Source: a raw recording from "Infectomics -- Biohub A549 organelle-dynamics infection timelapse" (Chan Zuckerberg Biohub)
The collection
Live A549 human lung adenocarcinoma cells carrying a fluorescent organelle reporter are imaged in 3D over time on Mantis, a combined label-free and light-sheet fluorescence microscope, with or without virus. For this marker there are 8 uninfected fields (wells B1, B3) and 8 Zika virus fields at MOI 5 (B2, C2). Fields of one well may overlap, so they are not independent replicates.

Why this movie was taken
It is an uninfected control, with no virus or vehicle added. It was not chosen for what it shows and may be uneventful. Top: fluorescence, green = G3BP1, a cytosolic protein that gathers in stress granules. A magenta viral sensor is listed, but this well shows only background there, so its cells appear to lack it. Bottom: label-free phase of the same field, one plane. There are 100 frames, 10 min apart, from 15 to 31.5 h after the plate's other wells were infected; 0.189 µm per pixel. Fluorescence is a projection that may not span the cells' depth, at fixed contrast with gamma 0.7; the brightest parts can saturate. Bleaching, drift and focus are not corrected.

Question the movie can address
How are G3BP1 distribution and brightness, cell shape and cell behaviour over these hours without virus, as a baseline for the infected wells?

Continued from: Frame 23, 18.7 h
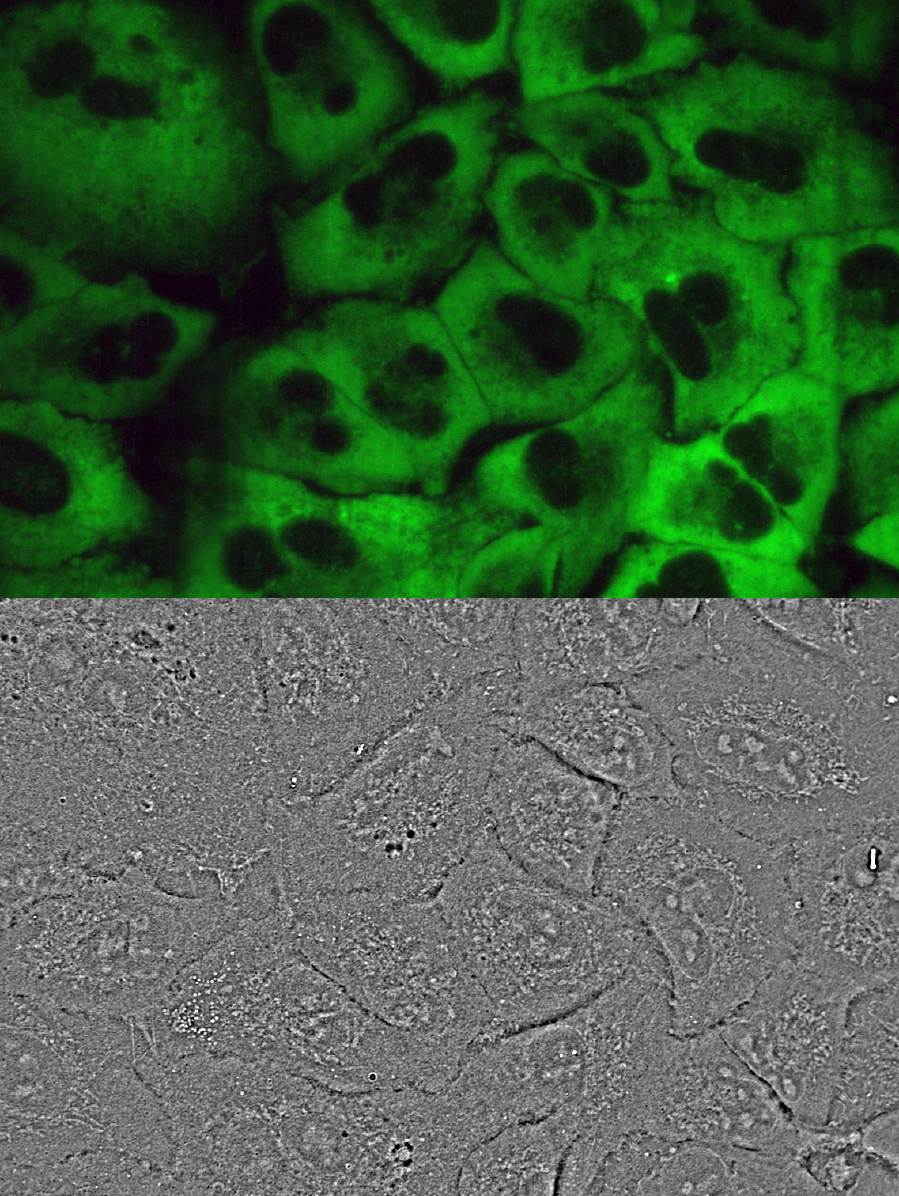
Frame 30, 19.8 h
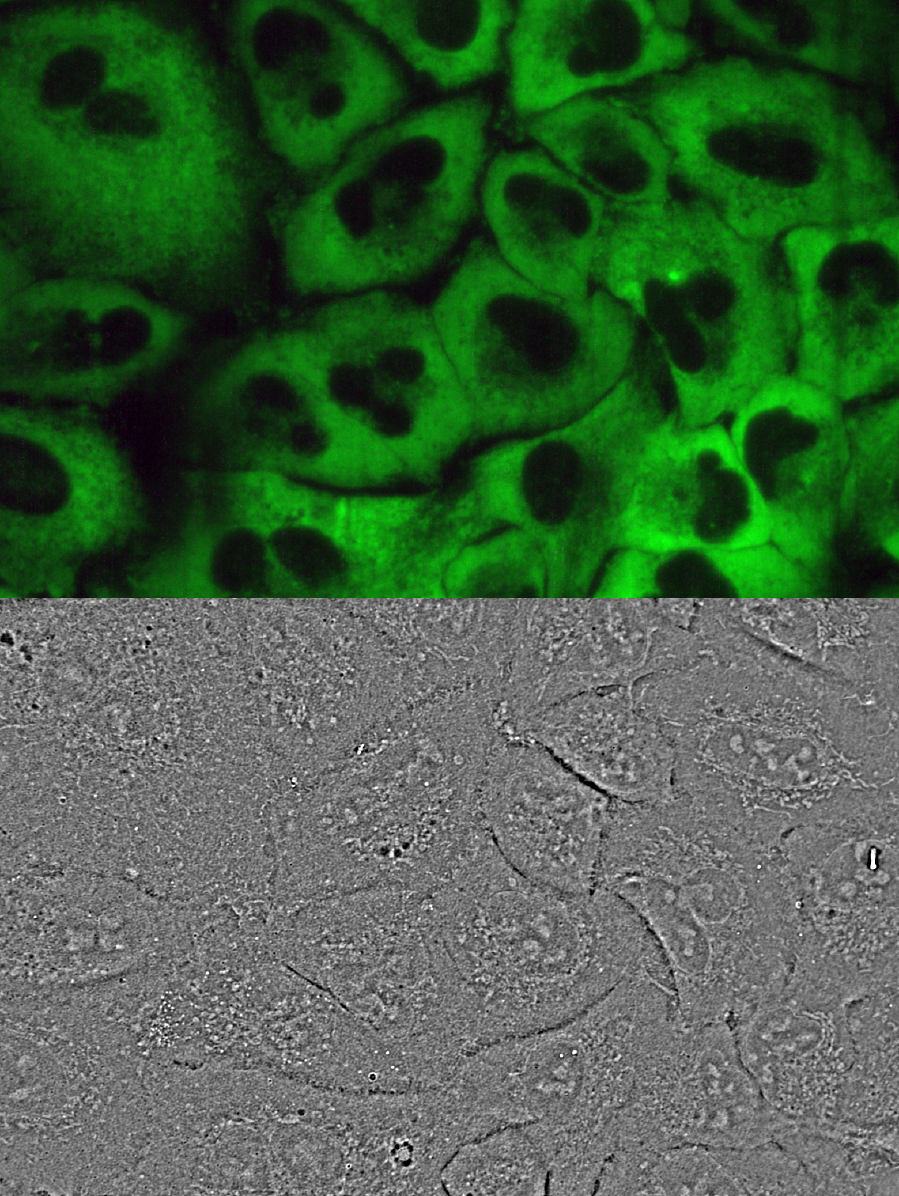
No cell divides in this interval, and the lower-right sisters continue to mature as separate interphase cells. Their nuclei stay sharply G3BP1-poor but change shape. The upper sister's lobes merge into a broader, notched outline, while the lower keeps a large nucleus with a small lobe, so post-mitotic nuclear form is still settling after two hours. The upper sister also becomes more compact and clearly bounded, probably as it contracts and adjusts its contacts.

The large upper-left cell resumes its advance and covers most of the bare space. Its thin edge moves roughly 8–15 µm, meeting the cells opposite at about 19.3–19.8 h, so migration of one big cell, not division, closes this gap. Its G3BP1-free spots mostly vanish and the dark droplets are no longer beside the nuclei, so they have probably moved or left the imaged depth.

A G3BP1-poor strip opens beside the cell with the cleft speck, whose elongated nuclear lobe lies close to that border. On the neighbours' side the signal fades gradually, so they probably thin or slope below the imaged depth there, besides any drawing in of this cell's margin. Because the speck stays at the cleft, a structure tied to the nucleus or centrosome region is plausible. Elsewhere G3BP1 remains granule-free.

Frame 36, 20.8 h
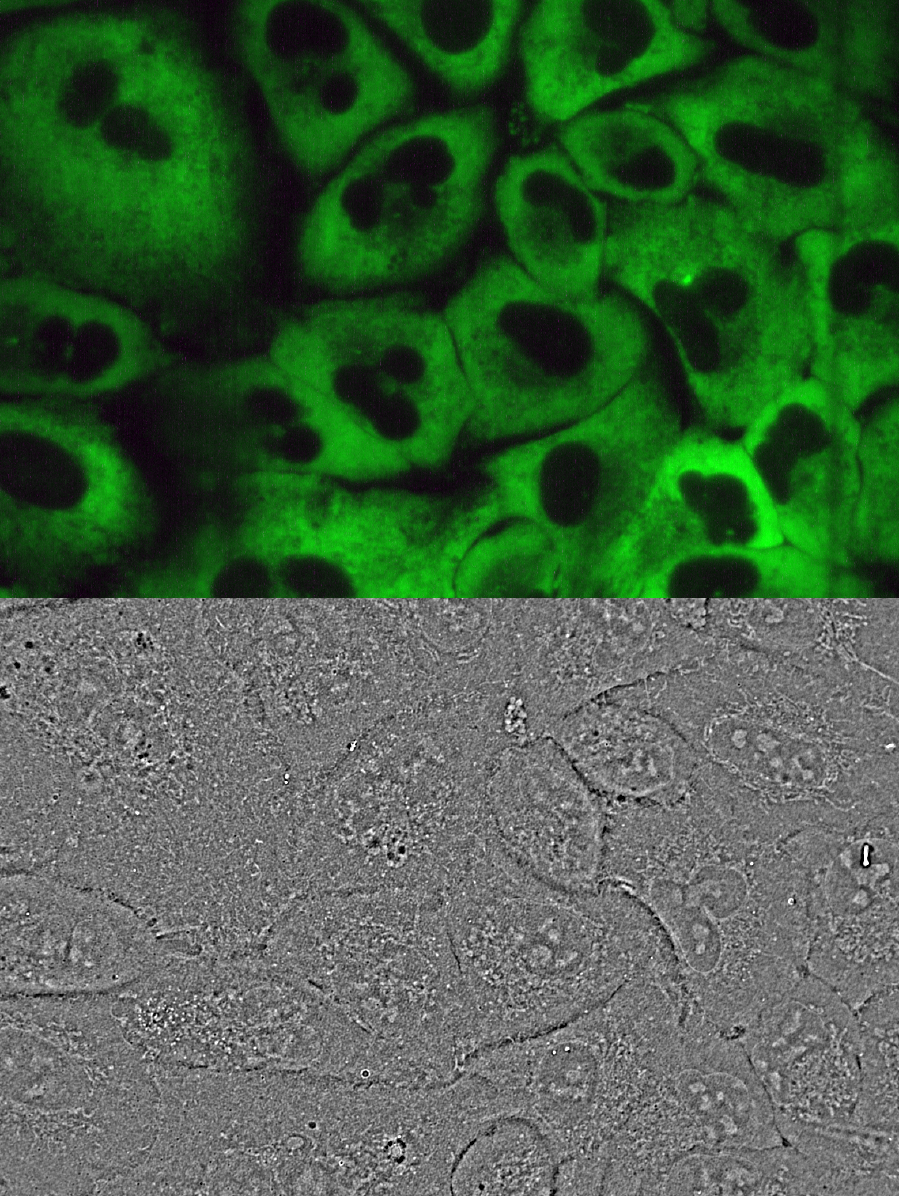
No cell divides, and the sheet looks slightly looser as several cells contract, thin or pull back. The space beside the cell with the cleft speck grows into a long curved G3BP1-poor gap, and that cell's elongated nuclear lobe stays against the edge with only a thin rim of G3BP1 outside it. The rim ends sharply, whereas the neighbours' signal fades gradually across the gap. Thinning or withdrawal of the neighbours is therefore at least as likely as retraction of this cell. At left, a tapered cell gains a strong phase outline, with fine strands at its tip that are probably retraction fibres. Other gaps also look wider, though a shift in focal height could exaggerate this.

The lower of the lower-right sisters keeps remodelling. Its nucleus, tall and narrow at 19.8 h, gradually becomes broad and deeply notched, so its form is unsettled three hours after division. Its G3BP1 is brightest in a crescent around the nucleus and fades across the opposite side, probably because the cytoplasm spreads thinner there.

A cluster of vesicles in the gap among the upper cells holds faint G3BP1, perhaps shed cytoplasm. The cleft speck persists, with no stress-granule pattern elsewhere.

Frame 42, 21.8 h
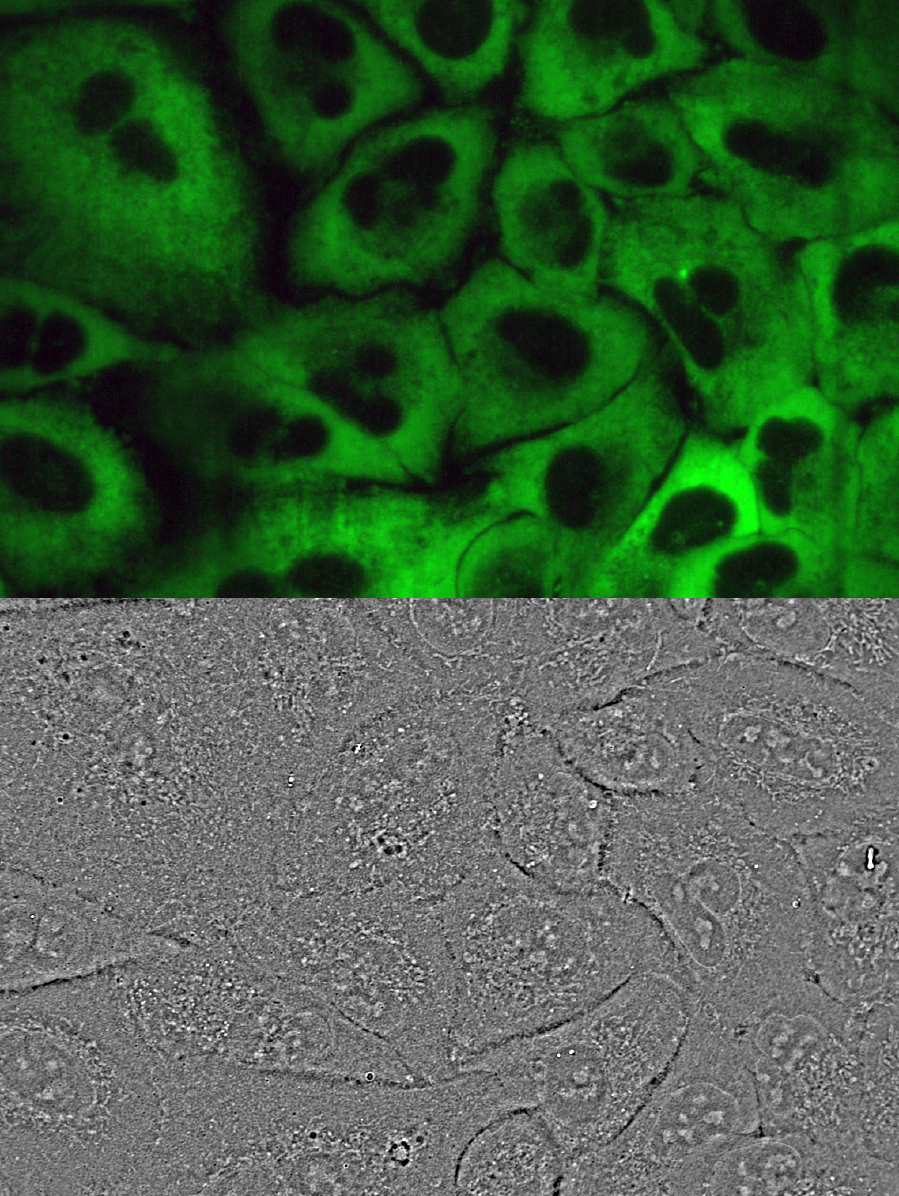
The lower of the two lower-right sisters changes most, pulling in its thin, G3BP1-poor side and becoming a compact, tapered cell. Its margin retracts most abruptly around 21.3 h, when a strong phase border and narrow gap appear beside the neighbour with the oval nucleus. Its notched nucleus rounds into a smoother oval by 21.8 h, perhaps as cytoskeletal forces on it change. Two compact G3BP1 dots over that nucleus stay with it while it rounds. Cytoplasm in envelope folds remains possible, but lasting small G3BP1 bodies in or on the nucleus would fit as well. The upper sister's nucleus stays deeply notched, so sister nuclei need not settle alike.

The tapered cell at left moves several micrometres away from the sheet, its nuclei advancing ahead of a drawn-out tail, which supports rear retraction during migration.

At 21.8 h many gaps look narrower and edges more ragged, but a simultaneous change across the sheet probably reflects a lower fluorescence focal height rather than coordinated spreading. No cell divides; the cleft speck persists, and G3BP1 shows no stress-granule pattern.

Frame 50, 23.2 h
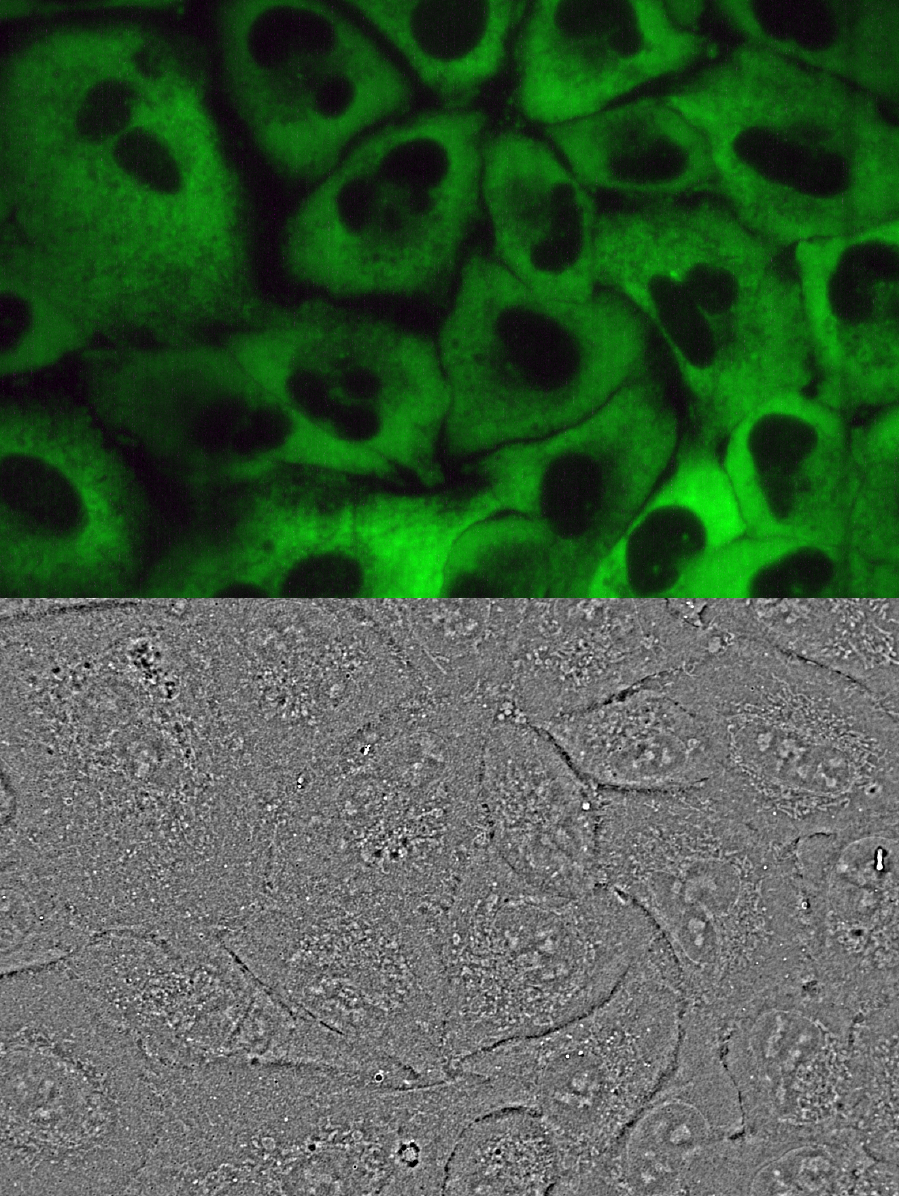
The lower-right sisters keep settling into interphase, and the upper one now reshapes its nucleus much as its sibling did. From about 22.3 h its deep notch fills in, leaving a smooth, tapering outline by 23.2 h, while the cell rounds out and gains a well-defined margin. The sisters' nuclear difference was therefore largely one of timing, contrary to my earlier suggestion, although the lower nucleus is now slightly indented again. That lower cell shifts several micrometres away, its specks still over the nucleus.

The tapered cell at left migrates nearly out of view, withdrawing its tail, so its movement is sustained. Near the top of the sheet, a small cell elongates and a G3BP1-free gap opens beneath it, probably as it pulls on its contacts.

Dark droplets in the large upper-left cell gather into a cluster from about 22.5 h and later coincide with a G3BP1-poor spot, consistent with lipid droplets or vacuoles displacing cytosol. No cell divides; the cleft speck persists though fainter, and G3BP1 otherwise stays diffuse.

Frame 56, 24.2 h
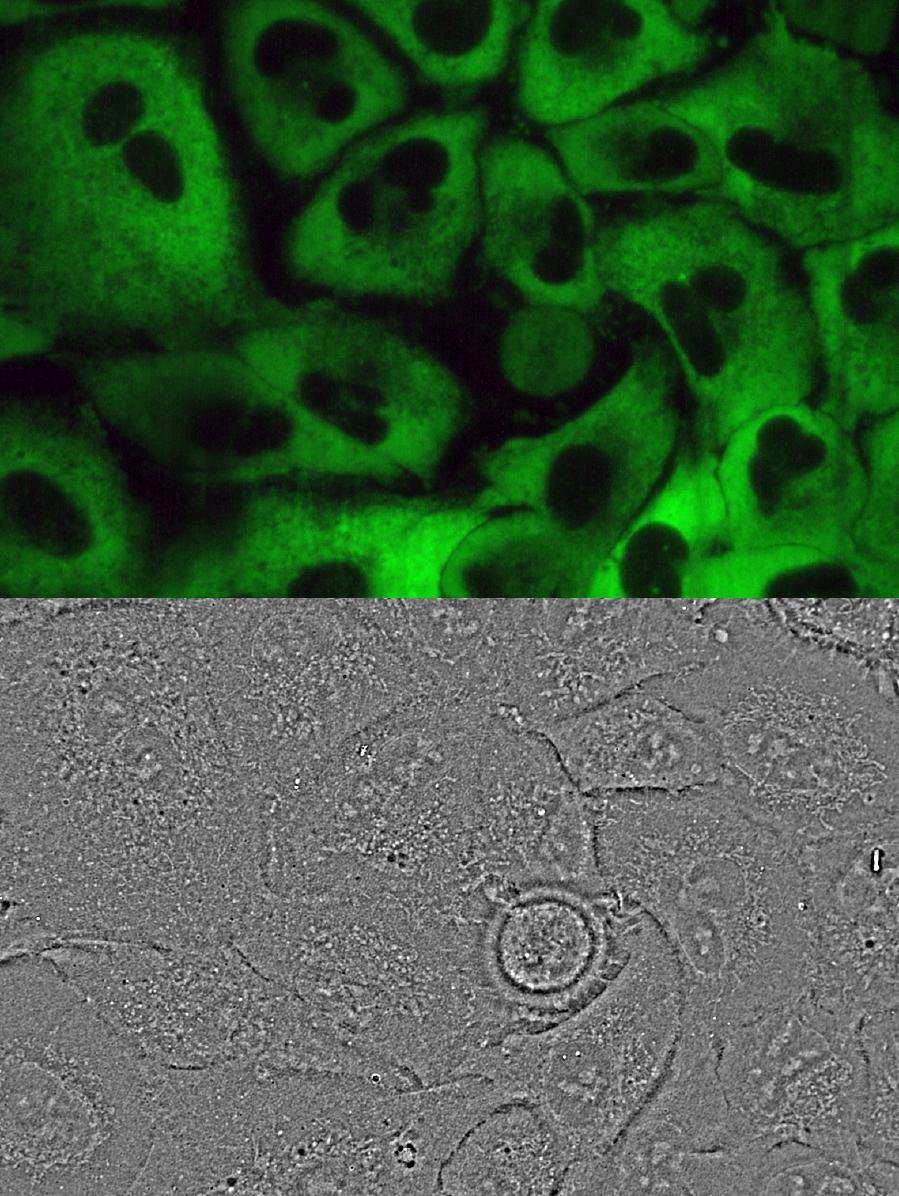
The central cell with the oval nucleus and a neighbour at the upper right corner enter mitosis together, the first in this field for several hours. At 23.7 h both nuclei still exclude G3BP1. By 23.8 h G3BP1 fills the central cell's nuclear space and its margins have pulled back sharply, so envelope breakdown and fast retraction fall within about 10 min of each other. The central cell is round by 24.0 h and a smaller sphere by 24.2 h, with retraction fibres and residual G3BP1-containing tags in the vacated gap. Its neighbours have not filled that space. It remains undivided at least 20 min after breakdown; chromosomes are unresolved, and its G3BP1 stays smooth.

The corner cell behaves alike within the same 10 min: its dark nucleus disappears into uniform, dimmer G3BP1, and its edge draws back on retraction fibres, opening a gap beside its spiky-margined neighbour. Most of it lies out of view.

The upper lower-right sister's nucleus turns deeply lobed again, so my earlier view that the sisters differed mainly in timing was premature; nuclear shape keeps fluctuating. The upper-left cell's droplets disperse, so that cluster was transient. The cleft speck persists.

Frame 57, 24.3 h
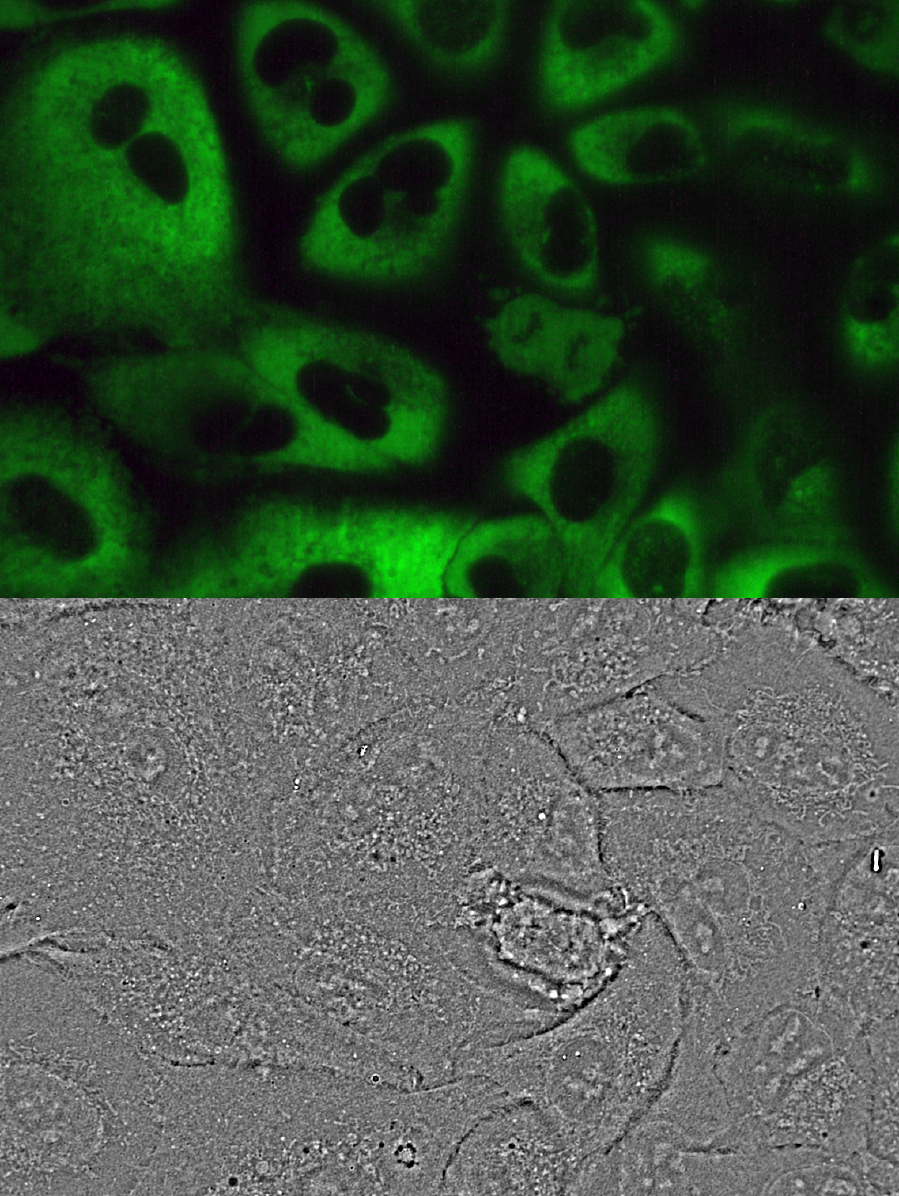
The central mitotic cell enters anaphase, about 30 min after its nuclear envelope broke down. Within 10 min the sphere has elongated, and two roughly parallel G3BP1-poor bands lie about 10 µm apart across its long axis. These are most probably the separating chromosome sets, dense enough to exclude the protein. Small blebs and projections cover its surface, consistent with the cortical contraction and loosening of late anaphase. No deep cleavage furrow is visible yet, so the cytoplasm appears undivided. G3BP1 otherwise fills the cell evenly, with no granules.

The corner cell at upper right now blebs and holds a mottled G3BP1-poor centre, so it is probably finishing division mostly out of view, slightly ahead of the central cell.

The cells to the central cell's right seem to lose G3BP1, but in phase they keep their borders, nuclei and organelles. The fluorescence plane has probably risen above these flatter cells, leaving only their taller regions in view, so this is neither protein loss nor retraction. Most of the wider fluorescence gaps have the same likely cause, and the cleft speck cannot be judged here.

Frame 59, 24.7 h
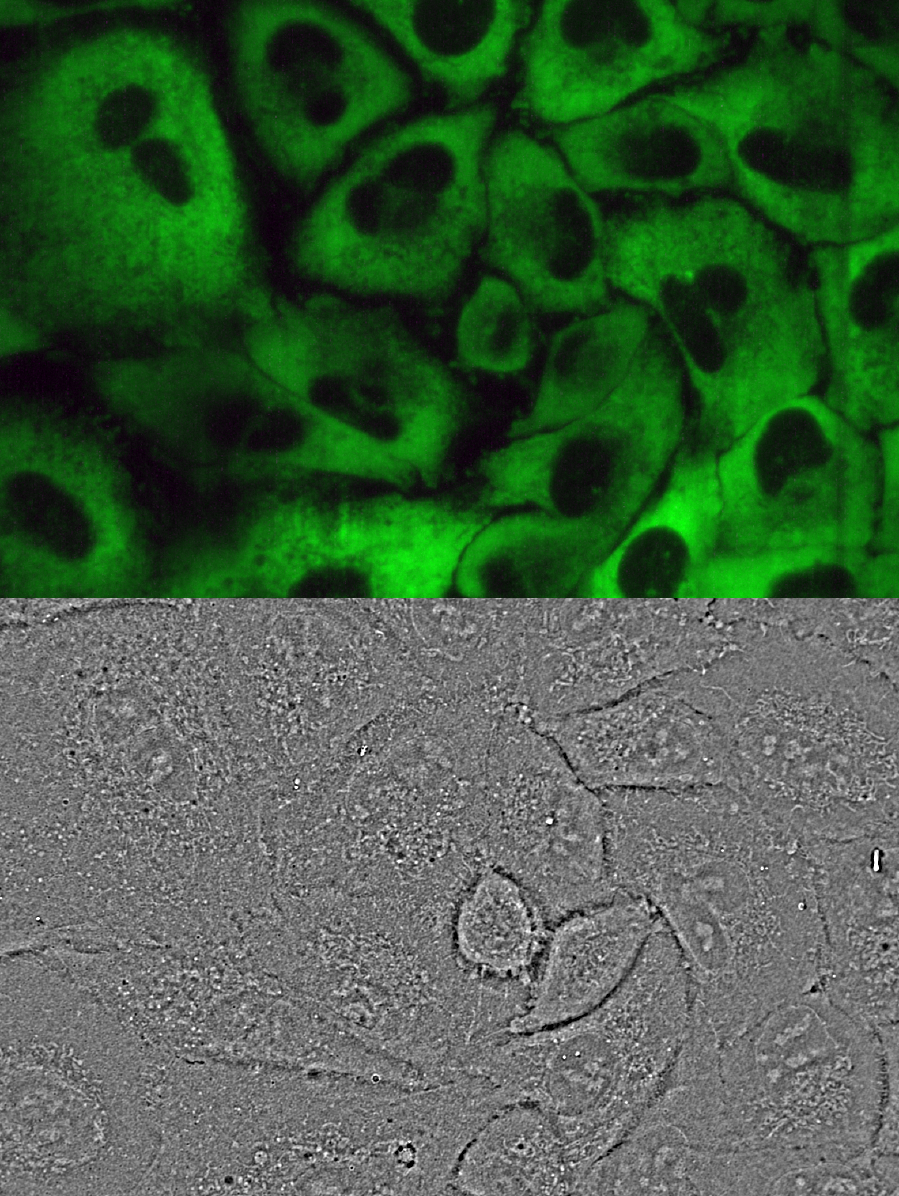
The central mitotic cell completes division: by 24.5 h two separate daughters stand where the elongated anaphase cell was, confirming that its two G3BP1-poor bands were separating chromosome sets. Envelope breakdown to two daughters took about 40 min, versus roughly 20 min for the lower-right cell. The left daughter is round and lightly blebbed, with a curved G3BP1-free band, probably still-compact chromatin; the right is more angular. By 24.7 h the right daughter has flattened into a tapered cell along its lower neighbour, while the left stays compact and ringed by fine processes. Perhaps the right found adhesions sooner. Both have dim, soft-edged nuclear areas, so exclusion of G3BP1 looks incomplete, though a lower focal plane would blur them too.

The corner cell at upper right has stopped blebbing and respreads with a G3BP1-poor nucleus, narrowing the gap that its rounding opened and supporting a completed division there.

The cells to the right regain full G3BP1 signal, supporting a focal cause for their apparent loss; other narrower gaps are probably focal as well. The cleft speck is visible again, and G3BP1 forms no granules in the new daughters.

